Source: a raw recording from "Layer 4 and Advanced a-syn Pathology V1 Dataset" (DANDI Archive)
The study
Alpha-synuclein preformed fibrils, which seed Lewy-like aggregates, were injected into mouse primary visual cortex (V1), and neuronal calcium was imaged there in vivo months later. One set of mice was used for layer 4 (3-6 months after injection), another for advanced pathology.

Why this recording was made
It is one of many runs, not chosen for its content. It is a spontaneous activity run in live Scnn1a-Cre:GCaMP8s mouse 1001, 4 months after injection; the file does not say whether this mouse got fibrils or was a control. GCaMP8s, mainly in layer 4 excitatory neurons, brightens when they fire; it does not label aggregates. Left: two-photon fluorescence, fixed contrast. Right: same field, dF/F against each pixel's 30th percentile in the clip, black 0% to white +72%; fine speckle is noise, embossed edges are motion. The clip covers 0-59.6 s in 150 frames, each averaging 4 raw frames taken at 10 Hz (raw frames 2352-2951 of 3000), so fast events are blurred. Frames were rigidly aligned and smoothed; bleaching was not corrected. Scale not recorded; orientation may be rotated or mirrored.

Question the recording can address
What calcium activity, if any, occurs in this field during a spontaneous run, and where and when?

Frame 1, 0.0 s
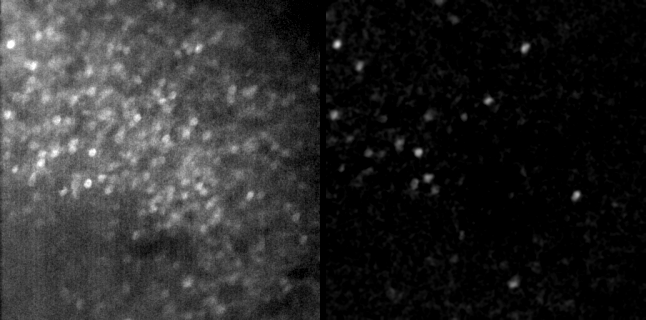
Layer 4 excitatory neurons of mouse visual cortex fill much of this field, packed as small somata that carry GCaMP8s. In V1 generally, these cells receive thalamic input, excite one another, and relay activity mainly to layer 2/3 while local inhibition keeps firing sparse. When a neuron spikes, voltage-gated channels admit calcium, which binds the sensor; brightness then falls as pumps and buffers clear it, so each transient outlasts the spikes that caused it. With no stimulus programmed, this run asks which cells fire on their own and whether they do so together. Seeded alpha-synuclein could alter that balance, but the mouse's treatment is unknown and aggregates are unlabelled.

At the start, activity is sparse: roughly a dozen somata stand clearly above their own baseline in dF/F, scattered through the densely labelled region, with a few isolated ones in the sparser tissue around it. Most labelled neighbours stay near baseline, including many that are bright in raw fluorescence, which also depends on sensor expression and focus. The active spots are compact and soma-sized, with no field-wide rise, which favours individual cells firing over a shared neuropil wave or motion. The poorly labelled dark patches are probably vessels or tissue with few expressing cells in focus.

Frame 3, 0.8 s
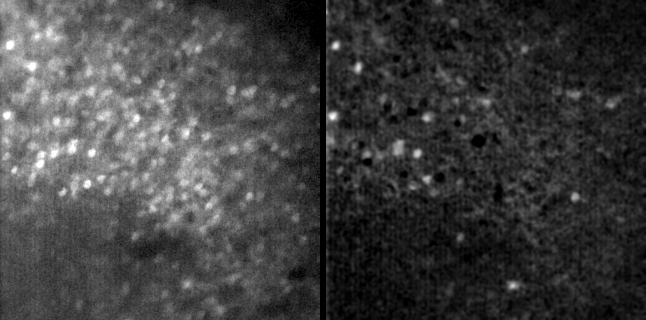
Between 0 and 0.4 s the layer 4 cells keep firing sparsely and independently. One soma in the dense region brightens while others dim, including one near the upper edge, consistent with calcium being cleared after earlier spikes. Most of the other active somata stay lit, so their calcium is still raised or they are still firing.

By 0.8 s GCaMP8s dF/F has risen modestly and abruptly across almost the whole field, by about 12% in densely labelled tissue and less in sparse tissue. Shared neuropil input, as occurs in mouse V1 during arousal or locomotion, could do this. The soma-sized dark spots that now stand out were already below their own baseline at 0.4 s and did not darken further, so they are quiet cells unmasked by the brighter surroundings rather than cells carried out of focus. The tissue does shift slightly sideways in this step, however, and some edges look embossed, so movement may add to the rise, and the newly bright cells toward the sparse side cannot yet be called active.

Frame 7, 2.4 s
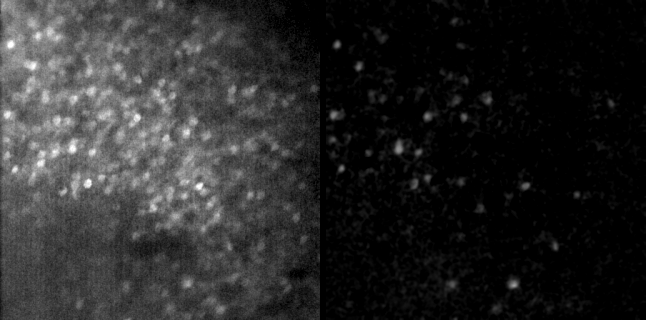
The layer 4 network returns to sparse, cell-by-cell activity. The field-wide GCaMP8s rise fades by 1.6 s, and the dark spots vanish with it because the surroundings sink back to the level of those quiet somata. A weaker rise at 2.0 s is gone by 2.4 s; brief neuropil activity or a small movement could each produce it.

The three brightest somata along the densely labelled side dim together, partly because the shared background falls and probably also as spike rates drop while pumps and buffers clear calcium. Two of them stay well above their surroundings, which suggests continued firing. A larger spot nearby, probably two touching somata, stays raised while its neighbour declines, so adjacent cells are not locked together.

Meanwhile, one soma in the dense cluster and another in sparser tissue light up by 1.2 s and stay above baseline through 2.4 s. That persistence after the field settles favours real firing, though movement obscures the exact onset. Of two cells toward the sparse side, one has been bright since the start and fades gradually, whereas the other appears at 0.8 s, peaks at 1.2 s and outlasts the field-wide rise, so it probably fired.

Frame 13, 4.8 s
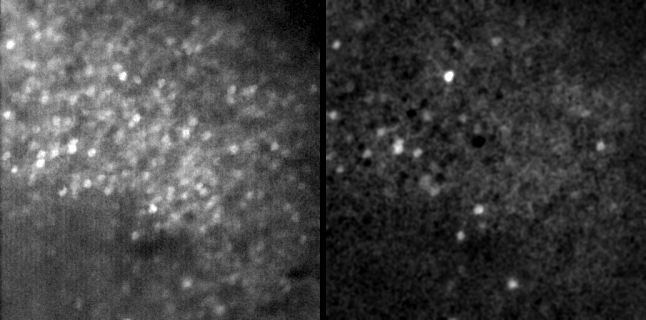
Individual layer 4 neurons keep firing at different times, and the clearest event is one soma in the upper dense region switching on. It is indistinguishable from its surroundings at 4.0 s, clear at 4.4 s and the brightest in the field by 4.8 s. Because it rises before the large field-wide change and its neighbours do not join it, a spike burst driving calcium entry is more likely than motion. A soma at the lower end of the dense cluster also strengthens from about 4.0 s, building on a weak earlier signal.

Other cells follow their own courses: the large, possibly double spot stays raised, probably through repeated firing, while a lower-cluster soma fades by 4.0 s as calcium is presumably cleared.

At 4.8 s, GCaMP8s rises by about 12% in labelled tissue and about half that in the sparse tissue below it. No sideways shift accompanies this rise, and the dark soma-sized spots are cells that were already below baseline, so it gives less sign of movement than the 0.8 s episode. Shared neuropil activity around quiet somata is the simpler reading; a small depth shift is not excluded, so cells newly bright only now remain uncertain.

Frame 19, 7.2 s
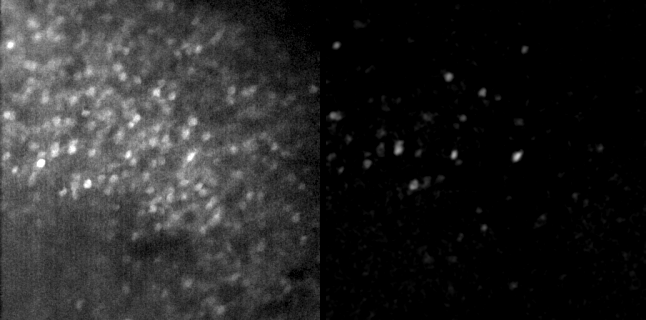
Activity passes from one set of layer 4 neurons to another. A soma toward the upper edge begins to brighten at 5.2 s, peaks around 5.6-6.0 s, then fades. The upper dense-region soma dims from its 4.8 s peak, as calcium is probably cleared after its burst. The large, possibly double spot strengthens until about 5.6-6.0 s, suggesting renewed spiking, before declining.

At 6.0 s GCaMP8s dF/F rises across the field, by about 20% in labelled tissue, and three separate somata begin to brighten. They are clearer at 6.4 s, after the field-wide rise has largely subsided, so real, loosely coordinated firing is likely, perhaps driven by shared input.

The largest dark spot, a soma sitting below its baseline throughout, disappears at 6.0 s because that cell itself brightens past its surroundings and stays up briefly at 6.4 s, so it probably joined the bout. Neuropil activity accompanying this recruitment is the likelier source of the shared rise, though movement remains possible. By 7.2 s the background is at or below baseline, while several somata fade slowly, the elongated one staying brightest.

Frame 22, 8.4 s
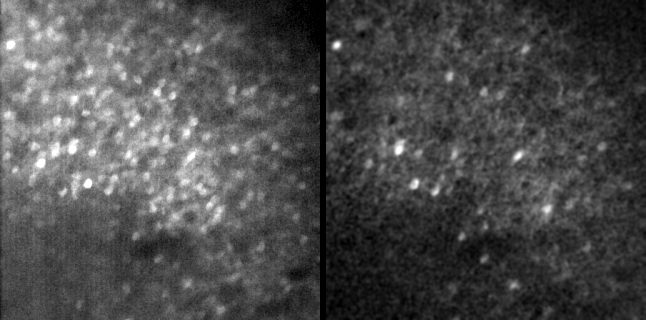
The layer 4 population shifts from a lull to a broad rise in activity. Through 7.6 s most active somata keep dimming, probably as calcium from the previous bout is cleared with little new spiking. GCaMP8s dF/F then lifts faintly across the field at 8.0 s and strongly at 8.4 s, by about 19% in labelled tissue and less in the sparse region below it. The tissue shows no sideways shift and the pattern of somata is unchanged, so shared input raising calcium in dendrites and axons (neuropil) is now the better explanation, although slight movement remains possible.

Two cells clearly exceed this background. The second member of the lower-cluster pair starts up at 8.0 s, before the main rise, and is bright by 8.4 s, and a soma in the lower dense cluster appears abruptly at 8.4 s; both probably spiked. The possibly double spot, the other lower-cluster soma and one near the upper densely labelled edge also look brighter, but they were already active and gain little beyond the background. The elongated soma and several upper cells gain little too, so recruitment is selective. Whether the last jumps outlast the field-wide rise will test this.

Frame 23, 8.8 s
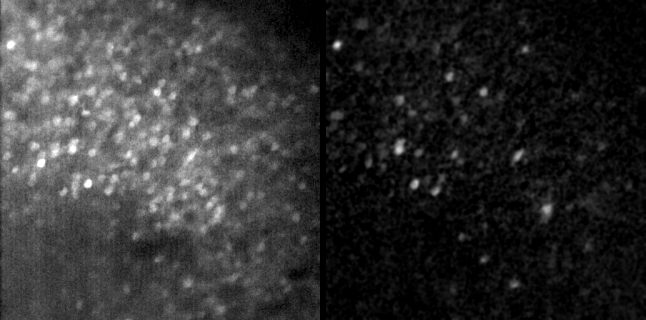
The shared part of the 8.4 s event ends while individual layer 4 neurons keep their calcium raised. GCaMP8s dF/F falls most of the way to baseline across both densely and sparsely labelled tissue within one 0.4 s step, yet the possibly double spot, the lower-cluster pair, the soma near the upper edge and the one in the lower dense cluster all remain clear. Their persistence supports real spiking, with lingering or renewed calcium entry, although much of their earlier jump was shared background.

An upper dense-region soma holds its brightness as the field darkens, so it probably fired late in the bout, while a second one nearby dims. The elongated soma loses mainly the shared background and keeps its own signal.

The collapse is not too fast for calcium clearance: in mouse V1, jGCaMP8s fluorescence fell by half in a median of 0.14 s after a visual stimulus ended (PMC10060165). A brief neuropil transient therefore fits both the rise and the fall, and the steady soma pattern gives no sign of a shift in depth.

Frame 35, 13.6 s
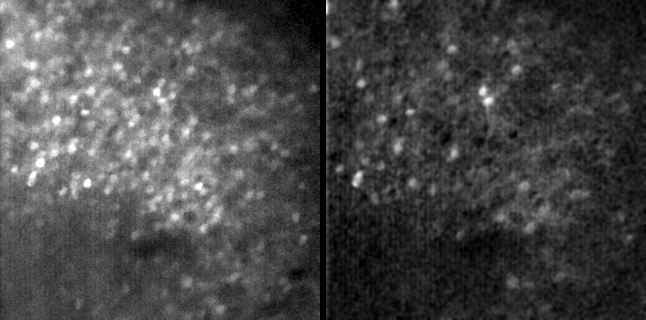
The layer 4 neurons go through a brief population rise, a quieter stretch with a few persistent cells, then broader rises again. At 10.0 s GCaMP8s climbs by about 15% in labelled tissue for a single 0.4 s step, and in that step an upper dense-region soma jumps well beyond the background while the lower-cluster pair strengthens. All stay bright at 10.4 s, when the background is back near baseline, so spike bursts within a shared event are likely; they dim slowly over the next second. The possibly double spot stays raised throughout, probably through repeated firing. The elongated soma and the lower dense-cluster soma fade by 12.0 s, consistent with calcium clearance.

The background rises again at 12.0-12.4 s. Beside the upper soma, a faint neighbour at 12.0 s brightens from 12.8 s and is prominent by 13.6 s, trailing a thin line that could be a dendrite or a product of movement. By 13.6 s another soma is bright at the lower dense edge, and GCaMP8s rises by about 16%, mainly in labelled tissue. The dark spots are somata already below baseline, so active neuropil around quiet cells could produce this pattern, but the tissue also shifts slightly sideways at 13.6 s, so movement probably contributes.

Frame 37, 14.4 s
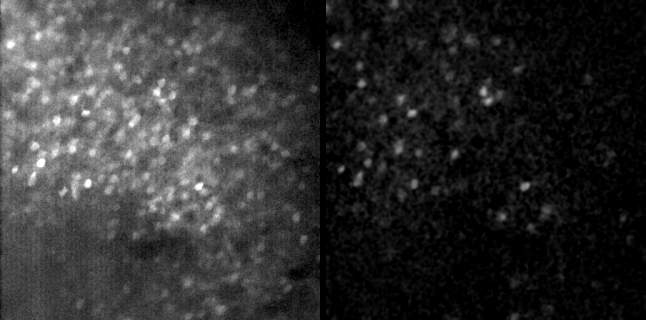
The broad rise eases and layer 4 returns to scattered, cell-by-cell activity. GCaMP8s dF/F falls steeply in labelled tissue by 14.0 s, then holds at about 6%, while sparse tissue is back near baseline by 14.4 s; many somata stay raised. The adjacent upper pair outlasts this fall and dims only gradually, so both neurons probably fired and are now clearing calcium. The thin line below them is gone by 14.0 s, just as the tissue's sideways shift reverses. Small processes can clear calcium faster than somata, but this coincidence makes movement more likely than dendritic calcium.

Other cells follow their own timing. One soma in the lower dense cluster and another in mid-field gain on the falling background at 14.0 s, suggesting fresh spiking; the first holds up better at 14.4 s. A soma toward the densely labelled side, faintly raised already, strengthens a little then, while the bright lower-edge soma fades quickly, so part of its peak may have been shared background or movement.

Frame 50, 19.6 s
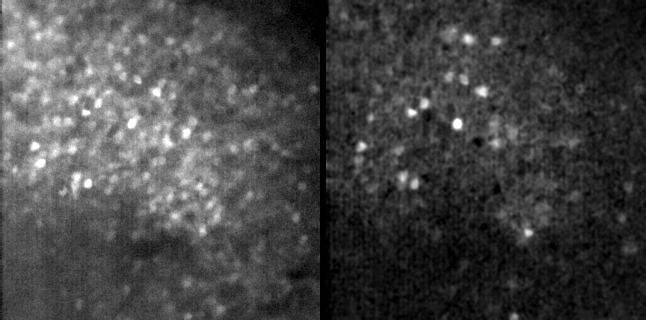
Layer 4 sinks into a lull, then a selected set of neurons fires in a new broad rise. At 15.2 s, within a brief field-wide rise of about 10%, a soma near the upper edge brightens and the adjacent upper pair stays raised; all fade by 16.8 s, probably as calcium is cleared. The thin line beside that pair returns at 15.2 s with several stretched-looking somata and soon fades, so movement remains likelier than dendritic calcium.

By 18.0 s most of the population is at or below baseline, yet an isolated soma in sparse tissue brightens. At 18.4 s another cell toward the sparse side and a soma along the lower edge of the dense region follow, with the background only slightly raised. These separate onsets in a quiet field favour individual spiking.

From 19.2 s GCaMP8s rises by 15-17%, mainly in labelled tissue. A mid-field soma, barely visible at 18.8 s, becomes brightest by 19.6 s, and a neighbouring pair and several upper cells also jump, probably through shared drive triggering spike bursts. The lower-edge soma instead dims. The tissue shifts slightly sideways by 19.6 s, after the rise has begun, so movement may add to it.

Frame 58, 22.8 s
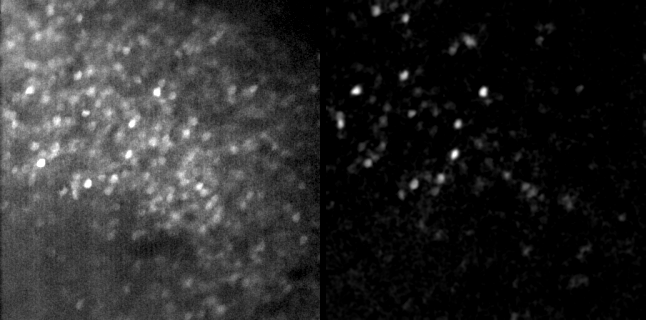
Firing passes from one set of layer 4 neurons to another across an episode of shared background rise. The mid-field soma and the brighter member of the neighbouring pair stay strongly raised through 21.2 s, even when the background dips at 20.8 s, so both probably kept spiking. The pair's brighter cell then falls sharply by 22.4 s, while the mid-field soma fades more gradually, as calcium is presumably cleared. An upper dense-region soma dims at 20.0 s but recovers by 20.8 s and remains bright, suggesting renewed spiking.

GCaMP8s rises broadly again at 21.2-21.6 s, with dark holes and embossed texture, so movement probably contributes. Below the mid-field soma, one cell appears weakly at 21.6 s and is bright by 22.4 s, when two somata toward the densely labelled side are also bright. All three outlast the background, which collapses to baseline or below by 22.8 s, favouring real firing. A thin line joining the new cell to a lower soma at 22.4 s is gone by 22.8 s, so it may be a process or motion.

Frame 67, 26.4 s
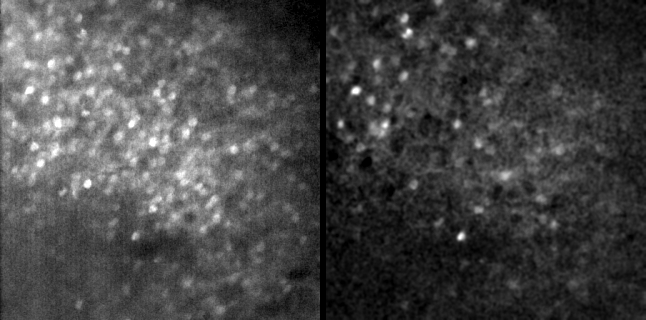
Layer 4 activity is handed on again: one group of neurons winds down as others come on, and a broad rise follows. Of three bright mid-field somata, the upper and lower ones fade between 23.2 and 24.8 s. The one between them stays bright until 24.0 s and then dims slowly, probably because its spiking lasted longer before calcium was cleared. A soma toward the densely labelled side remains bright throughout, suggesting repeated firing.

During a modest background rise at 24.0 s, a soma beside the dark patch appears. It persists faintly after the background falls, then brightens sharply by 26.4 s, well beyond its surroundings, so a fresh burst is likely. A lower dense-cluster cell peaks near 24.8-25.2 s and declines.

At 26.4 s GCaMP8s rises by about 16% in labelled tissue and less in the sparse tissue below it. The dark spots it reveals are somata that were already below baseline, since the map shows nothing below 0%, so they are not evidence of movement. Shared neuropil input is a likely source, though some streaking leaves movement possible.

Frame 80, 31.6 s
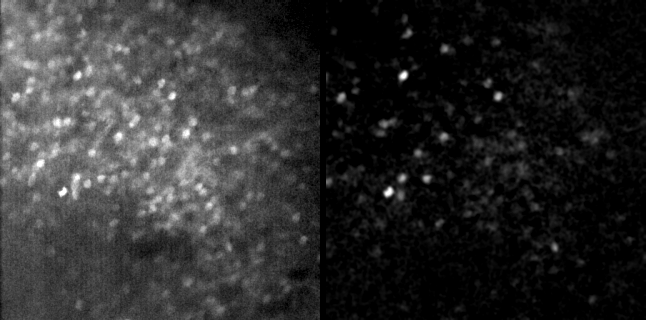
Layer 4 moves through several short-lived active sets into its most concerted bout so far. The soma beside the dark patch stays bright through 27.2 s but is lost by 28.0 s, probably because its burst ended and calcium was cleared. Cells along the lower edge and in the dense cluster then brighten around 28.0-28.4 s, and an adjacent upper pair at 29.2 s, mostly for a second or two. The tissue is displaced and the pattern of somata is least stable around 29.2 s, so some of these brief signals may be cells passing through focus.

By 30.0 s about a dozen somata, mostly on the densely labelled side, stand well above the background. Several were already rising at 28.8-29.2 s; most, including the brightest lower-edge cell and its neighbour, come on at 29.6-30.0 s. One upper soma lights up beside a cell that is fading, so recruitment is selective. Nearly all persist at 30.8 s, when a soma nearer the densely labelled edge has also become prominent. Many remain visible at 31.6 s with the tissue settled, so spiking clustered within about a second is likely, perhaps through shared thalamic or recurrent excitation.

By 31.6 s the GCaMP8s background has dropped close to baseline and most of these cells have dimmed. The upper soma and lower-edge cell stay brightest, suggesting longer or stronger firing.

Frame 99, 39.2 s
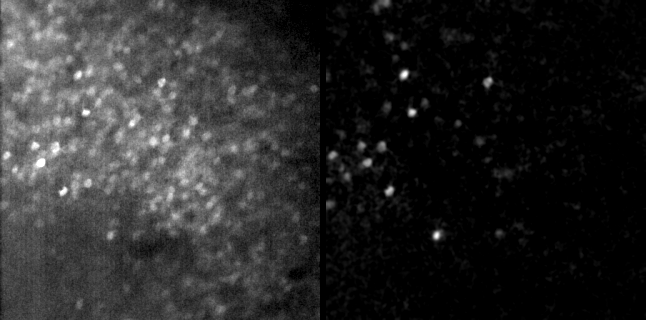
The layer 4 population settles from its concerted bout into staggered firing, and some participants later fire again. The upper soma dims by 32.8 s and is nearly lost by 35.2 s, probably as calcium is cleared, while the lower-edge cell declines but stays raised. A neighbour just above the upper soma switches on abruptly at 33.2 s, during a brief background rise, and one at the densely labelled edge follows by 33.6 s; both stay bright at 34.0 s with the field dark again. A mid-field cell comes on at 34.0 s and holds through 35.2 s. Such separate onsets and their persistence favour individual spiking.

From 36.4 s GCaMP8s rises even in sparse tissue, with some sideways displacement, so movement or neuropil may contribute. By 38.0 s the upper soma is bright again, joined by a cell below it that had been quiet since its bout at 20-22 s, and the lower-edge cell strengthens. All three outlast the background's collapse by 39.2 s, supporting renewed spiking, perhaps from shared input. Stretching of some somata at 38.0 s suggests motion too. A soma in sparse tissue below, faint at 34.0 s, strengthens by 36.8 s and peaks near 38.4-39.2 s, probably through repeated firing.

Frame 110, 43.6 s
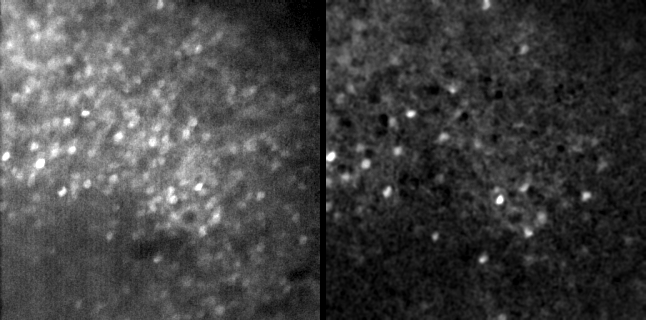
Layer 4 falls into a lull, then a largely different set of neurons starts firing, one after another. By 40.0 s the GCaMP8s background lies below baseline almost everywhere. The upper soma, the cell below it and the lower-edge cell dim together through 40.8 s, probably as calcium is cleared, with some loss shared by the whole field.

The upper soma is nearly lost by 42.8 s. The cell below it recovers at 42.0 s and stands out against the dark field at 42.4 s, so it probably fired again on its own; it dips by 43.2 s and brightens once more at 43.6 s. The lower-edge cell is lost by 43.2 s and returns only at 43.6 s, while the sparse-tissue soma fades.

During a field-wide rise at 41.6 s, a soma just below the dark patch appears and persists. A lower dense-cluster cell, faint at 42.0 s, strengthens at 42.4 s as the background collapses and is brightest at 42.8 s, favouring a spike burst. At 43.2-43.6 s another broad rise, strongest in labelled tissue, brings in several more somata; shared input or movement could contribute, so these latest onsets remain provisional.

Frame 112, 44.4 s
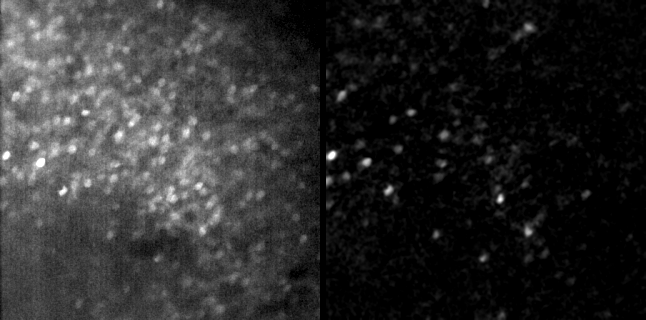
The shared part of the 43.6 s rise ends within 0.8 s, and layer 4 is left with scattered, individually active neurons. The GCaMP8s background eases slightly at 44.0 s, then falls to about baseline everywhere by 44.4 s. That last step is fast, but jGCaMP8s in mouse V1 can halve its signal in a median of 0.14 s (PMC10060165), so the end of a brief neuropil transient would suffice; movement in depth is not excluded.

The collapse tests the onsets I left provisional. Compact somata at the densely labelled edge, along the lower edge and in the lower dense cluster stay bright, as does the possibly double spot, supporting real spiking. The soma toward the sparse side fades steeply and an upper one is nearly lost, so shared background or movement may have supplied much of their peaks.

Two cells come on as others dim: one near the upper border appears at 44.0 s and persists, and another toward the densely labelled edge strengthens against the darkening field, probably through fresh spiking.

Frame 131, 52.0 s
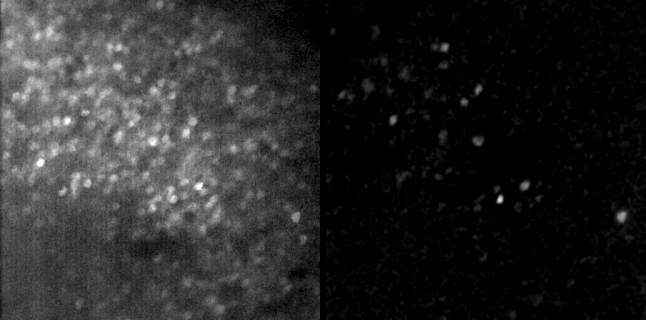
Layer 4 hands activity from one group of neurons to another while a single cell stays on throughout. The densely labelled edge soma, among the brightest at 44.4 s, dims over about 6 s and is lost by 52.0 s. That outlasts a typical GCaMP8s transient, so its spiking probably tapered off while calcium was cleared. Its neighbour and the lower-edge soma fade sooner. The compact soma in the dense cluster above the dark patch stays bright even when the background falls below baseline, suggesting repeated firing.

One upper-border soma peaks at 46.8 s and fades. Another upper soma appears by 48.0 s with two companions, then strengthens alone by 48.8 s and stays bright at 49.6 s against a dark field, favouring a spike burst. A dense-region soma comes on at 50.0 s, also in a dark field.

At 50.8-51.2 s the background rises weakly even in sparse tissue, so shared neuropil input or movement may contribute; the dense-region soma outlasts it. By 52.0 s several compact somata join, including an isolated cell on the sparse side that had already fired near 18 s and again near 22 s, so these scattered onsets are probably real spiking.

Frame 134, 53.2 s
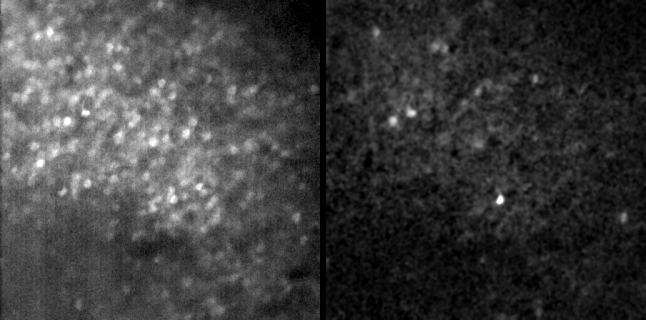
Layer 4 briefly quiets, then two nearby neurons stand out within a new shared rise. Through 52.8 s the GCaMP8s background sinks further below baseline while the isolated sparse-side soma and the neighbour of the persistent dense-cluster cell fade, probably as their spiking stops and calcium is cleared; part of this loss is shared by the whole field. The persistent cell stays brightest, suggesting repeated firing. A soma near the upper border strengthens against the darkening field, which favours a small burst of its own.

At 53.2 s the background rises within one 0.4 s step even in sparse tissue, somewhat more in labelled tissue, so neuropil input or a depth shift could both contribute. Two closely spaced somata on the densely labelled side exceed it: one was faint and fading, the other indistinct. Spiking is likely in both, whereas a weaker new spot toward the sparse side is provisional. Most other recently active cells barely exceed the background, so recruitment is selective.

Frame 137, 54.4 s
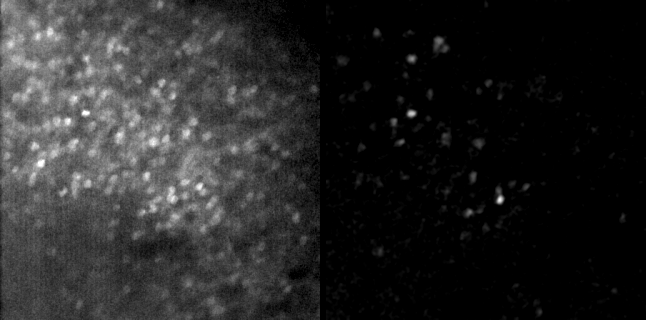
The broad event peaks and collapses, and layer 4 is left with many weakly active neurons rather than a few strong ones. The GCaMP8s background climbs further at 53.6 s, to about 19% in labelled tissue, with embossed texture and a few somata that truly darken, then falls below baseline almost everywhere by 54.4 s. Movement probably contributes, along with any neuropil transient.

The closely spaced pair separates: one soma brightens strongly at 53.6 s and stays prominent through the collapse, supporting a spike burst, while its partner fades steadily, so its firing was probably brief. A cluster near the upper border also outlasts the background. The soma just below it stands out only at 54.0 s and holds its brightness as the field darkens, favouring fresh spiking. Other faint somata surface across the dense region, perhaps from weak late firing or a changed focus.

The provisional sparse-side spot nearly disappears, so its rise may have been largely shared background or movement. The long-persistent dense-cluster cell eases from its 53.2 s peak as the shared background is lost, but stays far above its surroundings, so it is probably still firing repeatedly.

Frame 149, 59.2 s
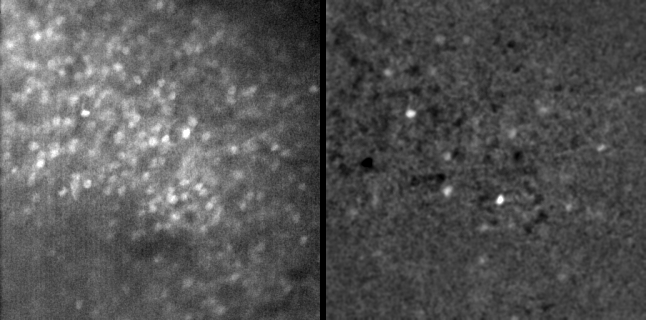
Layer 4 passes from one fading group to a small new bout, while one neuron stays active throughout. The upper-border cluster weakens by 56.8 s, as does the prominent soma on the densely labelled side, probably because spiking slows and calcium is cleared. The dense-cluster cell weakens at 56.8 s but is strongly bright again by 57.2-57.6 s and stays so at 58.4 s against a darker field, favouring renewed bursts.

At 57.6 s a lower-edge soma and a mid-field one brighten within a patchy rise. Both outlast its collapse, though the lower-edge cell fades more, so real spiking is likely in both.

At 59.2 s fluorescence rises by nearly the same absolute amount everywhere, including the dark patch and the dimmest corner, while the contrast of labelled somata against their surroundings is unchanged. GCaMP8s neuropil would favour labelled areas and a focus change would alter which somata stand out, so added stray light is the likely cause, not calcium. The densely labelled-side soma looks brighter, but its contrast is no higher than at 58.8 s, so it shows continued firing at most, not a new burst.

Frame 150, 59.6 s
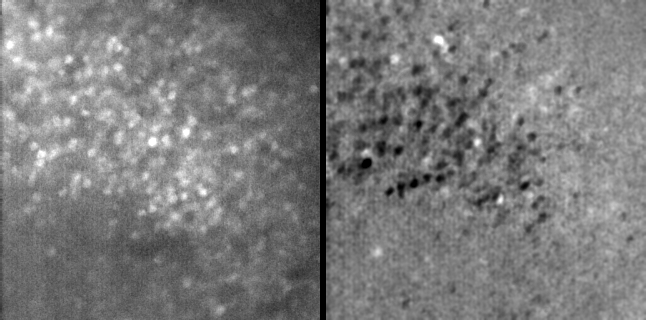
The brain has probably shifted in depth, so this last interval reveals little about layer 4 firing. Within 0.4 s, about one labelled soma in ten loses more than half its contrast against its surroundings, including cells along the lower edge, while others gain, near the upper border and in sparse tissue. Firing and calcium extrusion would not change so many quiet cells together, so a partly different set of cells has come into focus. The background meanwhile climbs by almost the same absolute amount in dense tissue, sparse tissue and the dark patch, the reverse of what GCaMP8s neuropil should do; stray light is the likely source. It also makes labelled somata look dark in dF/F, although most of them remain above their baseline.

The densely labelled-side soma loses most of its contrast, but focus loss and the end of firing cannot be told apart here. The persistent dense-cluster cell is still visible but smaller and weaker, probably because it has partly left focus. The new upper-border spots cannot be called active.

Over the clip, the better-supported activity is staggered firing by scattered neurons with occasional selective bouts. Nothing here ties that pattern to alpha-synuclein.

